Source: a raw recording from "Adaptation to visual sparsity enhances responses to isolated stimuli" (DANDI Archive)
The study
The authors image genetically targeted neurons of the motion-vision pathways in the optic lobe of living, head-fixed Drosophila by two-photon microscopy while the fly views light and dark patterns. They ask how these neurons adapt to stimulus sparsity, that is, whether contrast changes are rare and isolated or dense.

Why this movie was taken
It is one of many recordings in that collection and was not chosen for what it shows. It films Mi1 neurons (ON-pathway medulla cells) expressing GCaMP6f (brighter = more calcium; listed genotype +;UASGC6f;R19F01) in a 2-7-day-old female, in one optical plane. Top panel: fluorescence. Bottom panel: difference from each pixel's median in the clip (grey none, white brighter, black dimmer). It covers the first minute of 10 min: 168 frames, 0 to 59.29 s, each the average of 3 raw frames. Times are approximate because the frame rate (8.45 raw frames/s) was inferred. Images were background-subtracted, smoothed and enlarged 2x; contrast is fixed. Large alignment jumps were undone in 27 raw frames; whole-image jumps may remain. Speckle is photon noise, paired black and white edges may be motion, and faint stripes may be stray stimulus light. Scale, orientation, stimulus identity and stimulus times are not recorded.

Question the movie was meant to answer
Does calcium in Mi1 neurons change during visual stimulation, and if so, where and when?

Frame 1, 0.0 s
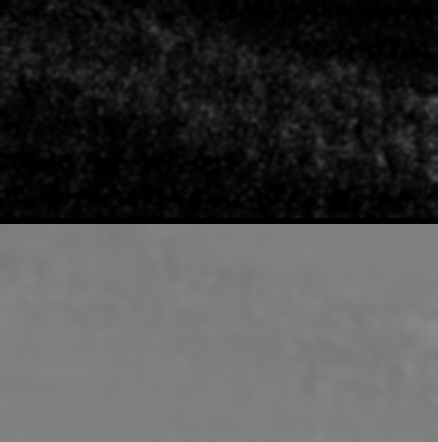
Mi1 neurons are resting close to their typical calcium level. GCaMP6f outlines only a dim, patchy band of neurites, and the difference panel is almost uniformly grey, with slight brightening at one end of the band that is too weak to call a response.

From other work, each medulla column contains one Mi1 cell, whose neurite runs through the layers with arbors mainly in M1, M5 and M9-10. Photoreceptors are inhibitory onto L1, and L1 releases glutamate that inhibits Mi1, at least partly through GluClα. Brightening therefore silences L1 and releases Mi1 from inhibition, so Mi1 depolarises, calcium enters, and the cell drives T4 motion detectors with acetylcholine. This sign inversion isn't made by one synapse alone: GABA receptors contribute, and Mi1 keeps its ON responses when GluClα is removed only from Mi1 [PMC6845231]. Mi1 signals mostly with graded potentials, so GCaMP6f should report a smoothed version of its voltage, rising quickly and decaying over some hundreds of milliseconds.

The patches in the band are probably arbors of neighbouring columns cut by the imaging plane, but I can't assign layers or separate single cells here. Because the columns map visual space, a local bright stimulus should raise calcium in a few arbors, while a full-field one should raise it across the band. The wider study asks how such responses adapt when contrast changes are sparse or dense. The stimulus at this moment is unknown, so quiet neurites don't prove darkness.

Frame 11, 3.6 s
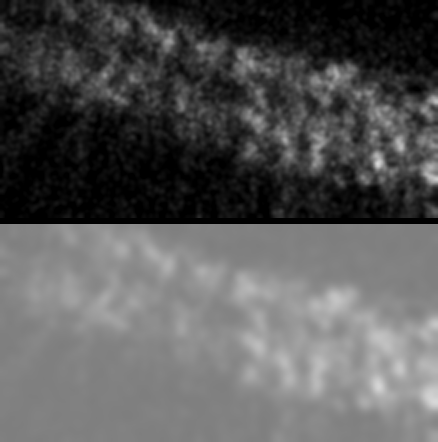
Mi1 neurons across the whole imaged band have just taken up calcium together. Apart from a weak, local rise at one end that fades by about 1.8 s, GCaMP6f stays near its resting level through 2.8 s. It has about doubled by 3.2 s and is four to five times its resting level by 3.6 s, so the rise took less than about 0.8 s. The difference panel brightens only over the neurites, without paired dark edges, while the surrounding tissue stays nearly grey. That argues against stray stimulus light or a sideways shift, though a small focus shift could add to it.

Because neighbouring columns rise together, the likely cause is a luminance increase covering much of the visual field, which would quiet L1 and release many Mi1 cells from glutamatergic inhibition at once. A brain-wide change in arousal could also raise calcium broadly, but would probably be slower and less abrupt. The arbors toward one end brighten most; they may be more strongly driven, or may simply hold more indicator or sit better in focus. Whether calcium now decays or holds will help separate a brief flash from sustained light.

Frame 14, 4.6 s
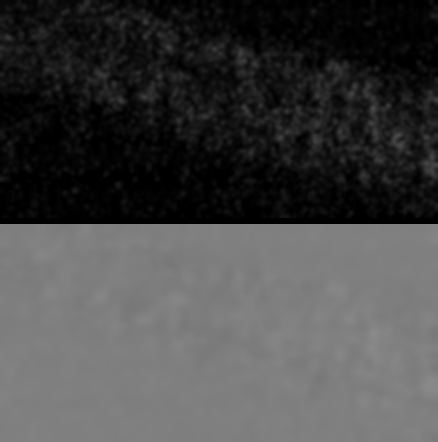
Mi1 neurons have cleared the calcium they took up together, completing a transient of roughly one second. GCaMP6f's excess over rest falls to about half by 3.9 s, a fifth by 4.3 s and under a tenth by 4.6 s, when the difference panel is almost uniformly grey. Arbors along the whole band fade together, but not equally: those at the brightest end keep about 60% of their excess at 3.9 s, those elsewhere 40–50%, so that end is driven slightly later or clears more slowly. This graded return makes a sudden focus shift a poor explanation for the whole event.

The depolarising drive had probably weakened by about 3.6 s, so calcium channels closed while pumps, exchangers and internal stores removed calcium. Indicator unbinding also slows the visible decay. When light is held on for 5 s, Mi1 calcium is known to peak and then settle to a plateau within 2 s [PMC6845231]. Here no plateau remains after one second, so a brief brightening is likelier than sustained light, though stimulus contrast could change this. No clear dip below the typical level appears, so nothing here marks a light-off response.

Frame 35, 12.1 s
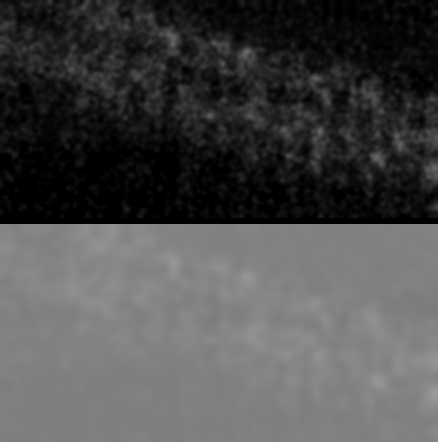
Mi1 neurons repeat the band-wide calcium transient four more times at a steady pace, so the first was not a one-off. GCaMP6f peaks along the whole band near 5.5, 7.5, 9.6 and 11.5 s and returns to, or close to, its typical level between peaks. At 12.1 s the modest signal across the band is the decay of the 11.5 s event.

Repeated, shared excitation followed by clearance fits recurring brightening over many columns, with L1 inhibition lifted each time; slow arousal becomes less likely. Counting the first event at 3.6 s, the five peaks are evenly spaced by about 2.0 s, so the drive is rhythmic. Averaged over the band, the responses show no steady decline. They do differ locally: the event at 7.5 s is strong in one half of the band and about half its usual size in the other. The end that was brightest at 3.6 s answers the later events about a quarter to a third less strongly, a possible sign of adaptation in those columns.

At the peaks, the brightening concentrates along the band's two margins, with a weaker interior, perhaps arbors in two layers joined by thinner neurites.

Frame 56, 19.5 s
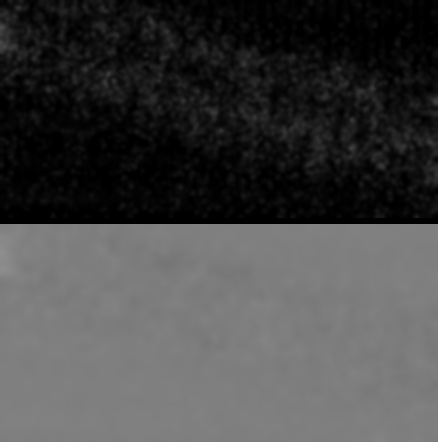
Mi1 neurons go through two more band-wide calcium transients, then the rhythm stops and they sit near their typical level from 17.0 to 19.5 s. GCaMP6f peaks at 13.5 s, is low at 14.6 s and peaks again at 15.6 s, so the excitatory drive returns after near-complete clearance. The seven shared transients seen so far are spaced by about 2.0 s and show no steady decline across the band, so any adaptation is small at this sampling. Mi1 is known to adjust to contrast almost at once (cited in [PMC8967382]), so even sizes from the start don't exclude adaptation.

That cycle predicts peaks near 17.6 and 19.6 s. No transient appears near 17.6 s and none is starting by 19.5 s. The brightening has therefore probably stopped, because Mi1 cells that had just answered seven times in the same way are unlikely to fail all at once. A weak patch at one end is too isolated to count as a response.

Many of the same arbors brighten in both transients. At 13.5 s thin parallel processes also appear beyond one margin, probably columnar Mi1 neurites running toward another layer. This supports reading the repeating patches as neighbouring columns.

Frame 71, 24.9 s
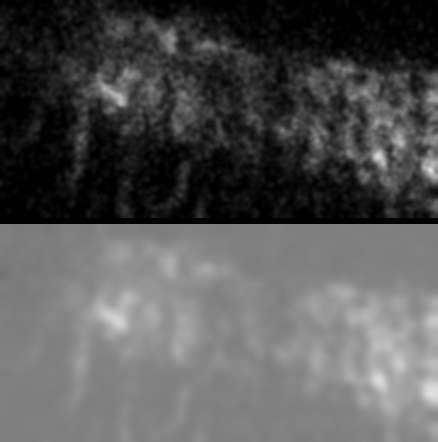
Mi1 neurons switch from shared, band-wide transients to activity in separate groups of columns. From 20.6 to 22.0 s, GCaMP6f is modestly raised in a few arbors along one margin, with fainter partners across the band, while the rest stays quiet. By 23.1 s this has cleared. Calcium then rises at one end of the band at 24.1 s, and by 24.9 s that group is much brighter and a second, distant group has joined, with weaker arbors between them. Thin columnar neurites light up beside the second group.

Since the medulla maps visual space, patterned or moving light probably now releases different columns from L1 inhibition at different times. The sampling can't separate a moving edge from independent patches, and a focus shift could contribute to the gap. No band-wide event fits the proposed 2 s cycle here, but the strong signal at 24.9 s argues that these cells were not exhausted. The weak end patch I dismissed at 19.5 s persists at 20.6 s, so it may have been a real local response.

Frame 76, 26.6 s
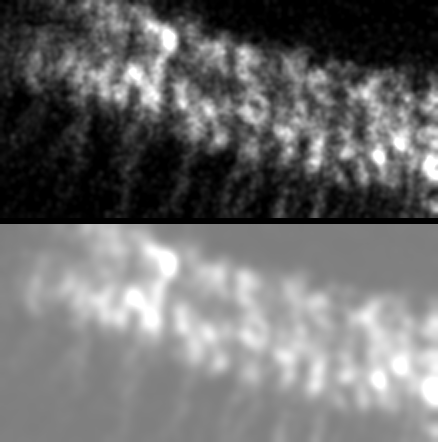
Mi1 neurons pass activity between groups of columns and then take up calcium together again. The group beside the lit neurites peaks at 25.2 s and then fades while its activity moves outward into columns nearer that end of the band. The other end group doesn't fade: GCaMP6f there holds a plateau from 24.9 to 26.3 s, which suggests continued or repeated excitation. By 25.9 s a sharply bounded group in the formerly quiet middle has switched on. Its arbors light up through the band's depth, with thin neurites below, as expected if whole columnar cells depolarise. Columns beside it join at 26.3 s, and by 26.6 s nearly the whole band is active, while the middle group has begun to dim slightly.

The middle cells were therefore responsive, which weakens my suggestion that a focus shift contributed to the gap. The order, ends then middle then everywhere, isn't a single sweep along the band. Changing light patches or bars, followed by broad brightening, probably lift L1 inhibition column by column; the stimulus remains unknown. The end group then nearly doubles from its plateau by 26.6 s, so these cells can add a new response to ongoing activity.

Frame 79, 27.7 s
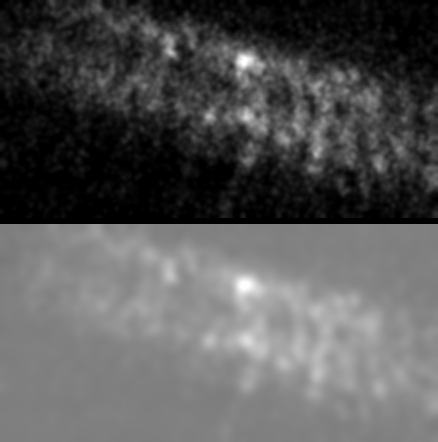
Mi1 neurons clear most of the shared calcium by 27.7 s, but columns peak and fade at different times, so this was not one synchronous flash response. The outermost arbors at one end are brightest at 26.6 s, a run of columns inward from them at 27.0 s, and a column near the middle at 27.3 s, so excitation moves inward from that end. On the other side of the middle, columns are already past their peak by 27.0 s, and those beyond them fade from 27.0 s. This leaves a dim gap beside the late column, whose arbors at both margins remain the strongest signal at 27.7 s. Their alignment across the band suggests one column, perhaps one Mi1 cell, released from L1 inhibition late. It sits at the same sharp edge where the middle group switched on at 25.9 s.

Staggered peaks fit a pattern that brightens different points in visual space within a few hundred milliseconds. Calcium lasts longer than such intervals, so the near-uniform activity at 26.6 s was probably overlapping local responses; my "broad brightening" was not needed to explain it. Differences in the cells' clearance could stagger the fading, but not the late rises.

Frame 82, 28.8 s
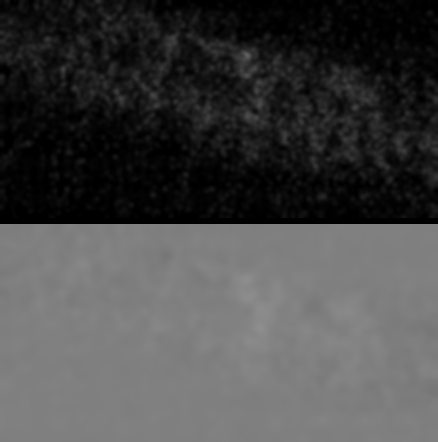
Mi1 neurons return close to their typical calcium level across the whole band, and no new column switches on, so the run of staggered local responses has paused. GCaMP6f falls steeply between 27.7 and 28.0 s, then more slowly until the difference panel is almost uniformly grey at 28.8 s. The late-responding column fades with its neighbours at both margins and leaves only a faint remnant, so its excitation was brief too, not sustained.

The even fading suggests that depolarising drive has ended in all these columns and calcium is being cleared, much as after the first transient. Either the brightening stopped or the pattern stopped changing. In Mi1, light that stays on leaves a plateau of raised calcium after the first peak [PMC6845231], so near-complete clearance favours dark or unchanged dim light over a newly bright, static scene, without excluding it. Calcium shows no clear dip below its typical level. Other work with GCaMP6f has seen Mi1 calcium fall below rest when L1 is activated (cited in [PMC6079023]), so a strong hyperpolarisation might have been visible if resting calcium left room to fall.

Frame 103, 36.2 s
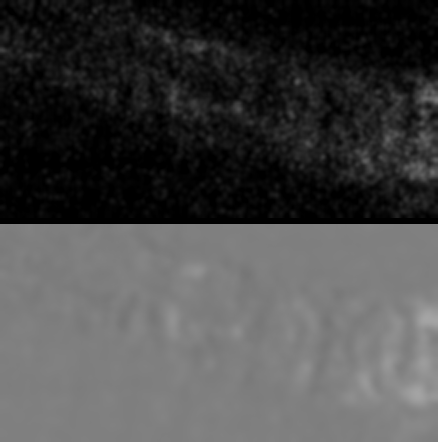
Mi1 neurons rest until about 31.2 s, then hold weak, local calcium for more than three seconds before one end responds. From 32.0 to 35.5 s GCaMP6f is raised by roughly half in columns of one half of the band, joined near 32.3–34.1 s by a group in the other half and, later, by arbors at the extreme end. At 34.8 s the raised arbors lie at both margins. This activity is far smaller than the earlier transients and has nearly gone by 35.9 s. By 36.2 s a different group at the opposite end is clearly brighter, again at both margins, while most other columns remain dim.

Weak, lasting activity in scattered columns fits dim or slowly changing light that only partly releases them from L1 inhibition. A slow focus change could add to it, but would not readily pick out separate groups. At 36.2 s, alternating bright and dark edges show that tissue also jumped sideways, which may have brought brighter arbors into view, so the end response is only probable.

No band-wide transient occurs from 28.8 to 35.9 s, so the early 2 s rhythm has not resumed. Weak responses could reflect weaker drive or less responsive cells; without the stimulus, this isn't evidence of adaptation.

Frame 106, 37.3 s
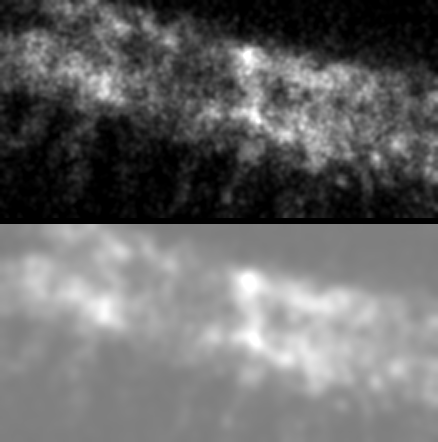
Mi1 neurons become active first over two thirds of the band, then in the remaining third, and some columns are excited again before their calcium has cleared. By 36.6 s the end group that was faint at 36.2 s has brightened strongly, along with the middle, while the far third stays quiet. That third joins by 36.9 s as the first end dims. The further rise makes the uncertain end response at 36.2 s more likely to have been real.

By 37.3 s calcium falls in a run of middle columns but still climbs in the far third. On the other side of that dimming run, columns that had levelled off or slightly faded at 36.9 s rise again, roughly doubling, while the outermost end keeps fading. The edge of this rise is sharp and bright through the band's depth, with thin neurites beneath, suggesting one or a few whole columnar cells. It is the same column that bounded the activity at 25.9 and 27.3 s, so the boundary probably marks something fixed, such as the limit of a bright region in visual space.

The order fits brightening that travels across visual space, lifting L1 inhibition in turn, then a second bright feature. Changing patches remain possible. Renewed excitation within about 0.7 s argues against a long refractory state.

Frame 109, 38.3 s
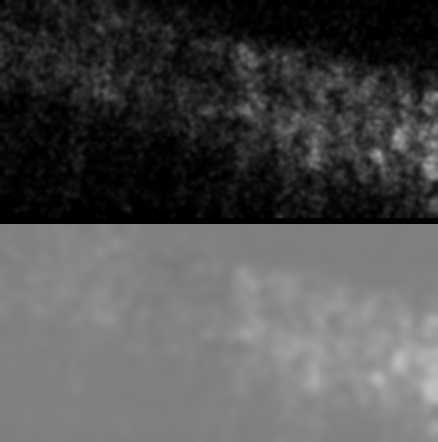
Mi1 neurons finish the second excitation at the end that led the previous sequence, then clear most of their calcium. By 37.6 s GCaMP6f falls in the late-responding far third and starts to fade at the sharply bounded middle edge, yet rises between that edge and the near end, reaching the outermost arbors, which had been fading. Along the margin that bears the thin neurites the signal resolves into regularly spaced stripes, probably neighbouring columns, though a small focus shift may sharpen them.

Calcium then drops across the band by 38.0 s. At 38.3 s the far third keeps only about a tenth to a fifth of its excess, while the near-end arbors, which peaked last, still hold more than a third. Later excitation explains this best, although slower clearance could add to it.

The second rise ran from the middle toward the end, opposite to the first sequence, so my idea of brightening travelling one way is weakened. Changing patches, or a pattern that reverses, would also lift L1 inhibition in this order.

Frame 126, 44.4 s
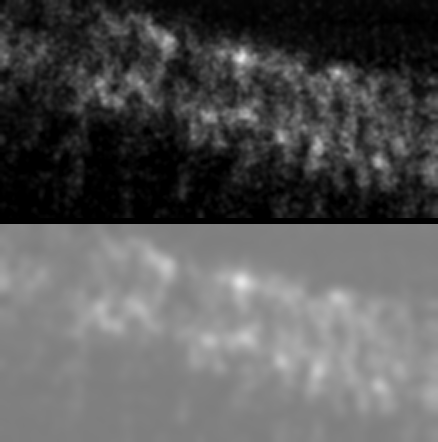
Mi1 neurons clear their remaining calcium, rest only briefly, then respond again, first in small groups and then across the band. GCaMP6f is near its typical level from 39.4 to 40.8 s, so the near-end residue was temporary. Arbors at the extreme far end then rise slowly from about 41.2 s, reaching roughly three times their resting level by 43.0 s. By 43.3 s one spot in the near half brightens at the margin away from the thin neurites, with weaker signal across from it, probably one or two columns; it persists to 44.0 s. The blurred near-end strip from 41.5 to 42.6 s is an alignment fill, not a response.

Between 44.0 and 44.4 s calcium jumps along nearly the whole band, so most columns join within about 0.35 s of each other. Narrow gaps stay dim and thin neurites show below some arbors. The early arbor is still bright, while the arbors at both ends are weaker than much of the middle. Uneven or slightly staggered drive is therefore more likely than fixed differences in indicator.

Local brightening followed by wider coverage probably lifts L1 inhibition from more columns. The strong recovery argues against lasting exhaustion.

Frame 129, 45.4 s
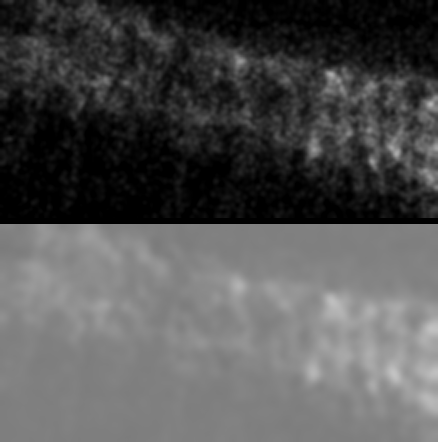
Mi1 neurons at both ends of the band are still filling with calcium when those in the middle have nearly levelled off, so this broad response was again built from columns driven slightly apart in time. Between 44.4 and 44.7 s GCaMP6f about doubles in the two end groups, while the middle columns rise only a little. Most columns are brightest at 44.7 s. By 45.1 s the middle and the far end have lost roughly a third to a half of their excess, but the outermost near-end columns hold almost all of theirs. At 45.4 s most of the band is dim, with residual calcium concentrated in that end third. The weaker ends at 44.4 s were therefore at least partly caught early in their rise, which supports uneven drive over fixed indicator differences.

In that third, evenly spaced stripes join the two margins at 44.7 s, and thin neurites continue beyond one of them. This strengthens the reading of two arbor layers linked within individual columns.

From the middle to the near end the order resembles a sweep outward; the far end's early fading doesn't fit a single one-way sweep along the whole band. Changing patches, or an expanding pattern, could lift L1 inhibition this way. The shared decline suggests the drive has weakened, leaving clearance and slow indicator unbinding to set the fade.

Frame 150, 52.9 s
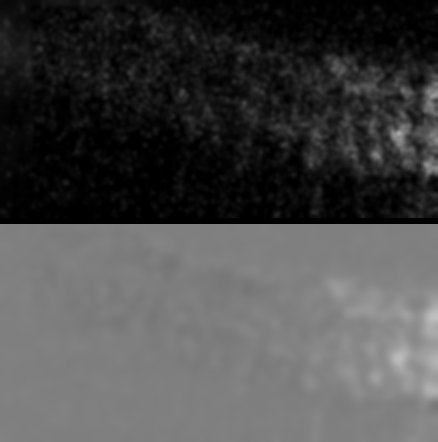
Mi1 neurons fire a second, local response on the tail of the broad one, rest, and then respond again in one end third of the band. The end third that held residual calcium falls further by 45.8 s, then brightens again by 46.2 s: its evenly spaced columns regain about half to two thirds of their 44.7 s signal through the band's depth, while the rest of the band keeps clearing. By 46.5 s that third is already fading as a narrow group in the other half rises weakly. These rises during general clearance show fresh excitation, not slow decay, and they come only about 1.5 s after the broad peak, so the cells recover quickly.

The band is near its typical level from about 47.9 to 51.8 s, apart from a faint rise in one half near 50.8 s. By 52.9 s the end third is bright again, most strongly at its outermost columns, with a faint neurite below, while the rest stays quiet. A local brightening probably lifted L1 inhibition only there. A tissue shift at this moment may alter apparent brightness, but the alignment fill lies at the opposite end and cannot itself explain this signal.

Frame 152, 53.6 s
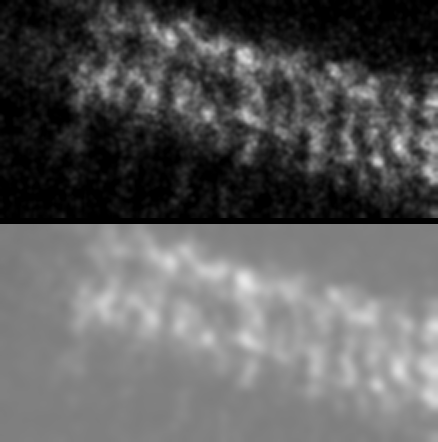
Mi1 neurons take up calcium in sequence along the band, from the end third active at 52.9 s toward the opposite end. By 53.3 s GCaMP6f has risen sharply in that third and moderately in the middle, while the far columns are barely raised. By 53.6 s the far columns are bright at both margins and the middle has brightened further, while the leading third has begun to dim, especially in the stripes joining its margins. The response at 52.9 s was therefore probably the start of this sequence, not an isolated local one.

Because the medulla maps visual space, a bright edge crossing the scene would lift L1 inhibition column after column in this order. Patches brightening in turn could do the same. Excitation spreading between Mi1 cells is less likely, since earlier responses ran in other orders. A small tissue shift by 53.6 s can't explain the opposite changes at the two ends. The early fading suggests that each column's drive is brief.

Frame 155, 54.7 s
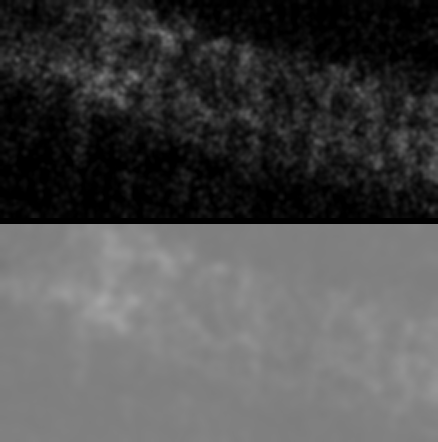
Mi1 neurons complete the sequence at the far end of the band, then clear most of their calcium everywhere. By 54.0 s GCaMP6f rises further in the far group, now the brightest, and spreads to columns beyond its earlier edge, while the middle and much of the leading third fade. All groups fall by 54.3 s. By 54.7 s most arbors keep about a fifth to a third of their peak excess, with the clearest residue in the late-responding group. The signal in the outermost far columns may be the sequence's last step, though a small tissue shift could contribute.

This strengthens the case for brightening that crossed the mapped visual field in about a second, lifting L1 inhibition in turn; ordered patches remain possible. The leading third still outshines the middle at 54.0 s, despite starting earlier, so peak size, drive duration or clearance must differ between columns.

Thin neurites below the far group stay visible at 54.3 s as its arbors dim, perhaps because calcium clears more slowly there or the focus shifted slightly.

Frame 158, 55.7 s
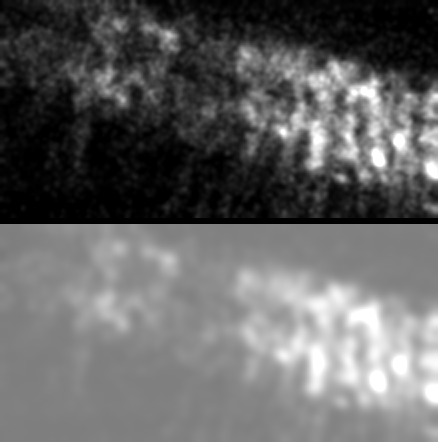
Mi1 neurons at the two ends of the band take up calcium again almost together, then diverge: one end fades while activity at the other grows and spreads inward. At 55.0 s GCaMP6f still falls in the middle, but the far group has stopped falling at about three times its resting level and the outermost columns of the former leading third have begun to rise. By 55.4 s both have risen sharply, with the middle quiet. By 55.7 s the far group is dimming, while the leading side is much brighter and active up to a fairly sharp boundary near the middle.

Onset at opposite ends doesn't fit one bright edge retracing the last sweep; separate bright features or changing patches probably lift L1 inhibition at both ends. The far group's second rise, within about 1.5 s of its last peak and before it had cleared, again argues against exhaustion.

Parallel stripes and compact bright spots, perhaps dense arbor swellings, stand out on the active side. A focus shift may sharpen them, but wouldn't readily explain the opposite changes at the two ends.

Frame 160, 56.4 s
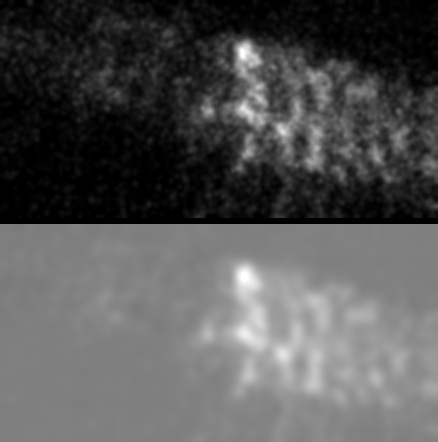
Mi1 neurons carry the calcium rise inward from the active end to the boundary column near the middle, where it stops, and the whole band then begins to clear. By 56.1 s GCaMP6f has risen sharply in that boundary column, at both margins and between them, while the outermost columns and their compact bright spots are already fading. By 56.4 s all are falling, but the boundary column remains brightest and the far group is almost at its typical level.

The opposite changes on the two sides of the active region fit drive arriving later at the boundary, probably as brightening moves through the visual field and lifts L1 inhibition column by column. Beyond it, only a small arbor group rises, more weakly. Those columns responded at 53.6 s, so they probably received little brightening now, rather than being unable to respond.

The boundary lies at the same column that bounded activity at 25.9, 27.3 and 37.3 s. At 27.3 s, as now, activity ran inward from the end and stopped there; at 37.3 s it started there and ran outward. A fixed limit is therefore likely, probably the edge of a bright region in visual space, although a change in the tissue plane there can't be excluded.

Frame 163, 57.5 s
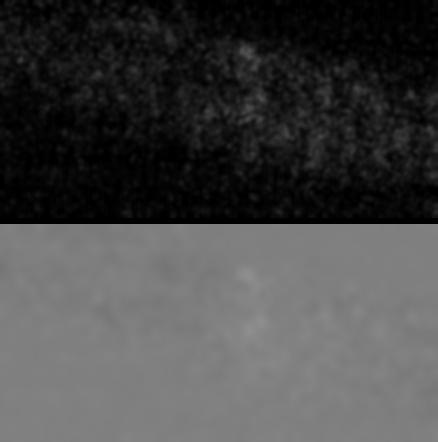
Mi1 neurons on the active side clear almost all their calcium over about a second, and no new column switches on, so the inward progression really did end at the boundary column. GCaMP6f loses roughly half its excess by 56.8 s, then falls in smaller steps until the difference panel is almost uniformly grey at 57.5 s. The boundary column leaves the last residue, at both margins, while the small arbor group just beyond it fades too.

The boundary column and its neighbours dim in parallel, so its later and higher peak probably explains most of that residue, without needing slower clearance. Excitatory drive has probably ended across this side, leaving calcium removal and indicator unbinding to set the fade.

The columns beyond the boundary stay quiet throughout, which makes a merely delayed continuation of the sweep unlikely. Slight darkening among them at 57.5 s is no larger than the noise, so I wouldn't call it renewed inhibition by L1.

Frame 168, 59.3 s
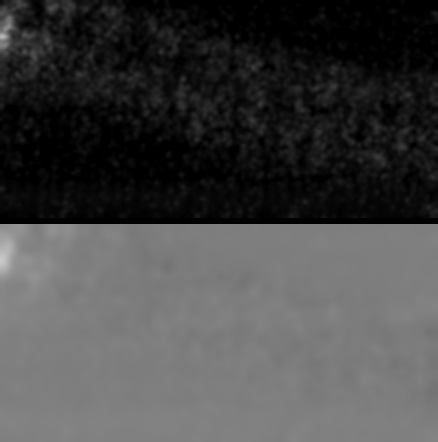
Mi1 neurons finish clearing the last response, then a small group at the extreme far end takes up calcium while nearly all other columns rest. The boundary column's residue is gone by about 58.2 s. GCaMP6f then rises stepwise in the outermost far arbors from 58.6 to 59.3 s, to three or four times its resting level, with weaker signal in their immediate neighbours. The active side stays near its typical level.

A local brightening at that edge of the mapped visual field probably lifts L1 inhibition there, perhaps at the start of another sweep, but the clip ends before any spread. The same arbors rose slowly from about 41.2 s, about three seconds before a broad response. The rise covers only part of the band's depth, so a focus change could contribute, but the tissue shows no clear sideways drift and no paired dark edge, which favours real calcium entry.

Across the minute, Mi1 calcium rose repeatedly, first in shared transients, later often column by column. Two other flies filmed over the same minute show the same count and spacing of early transients and a similar later timetable, so a common visual programme is the likely driver. Stimulus content, response latency and adaptation remain unestablished.

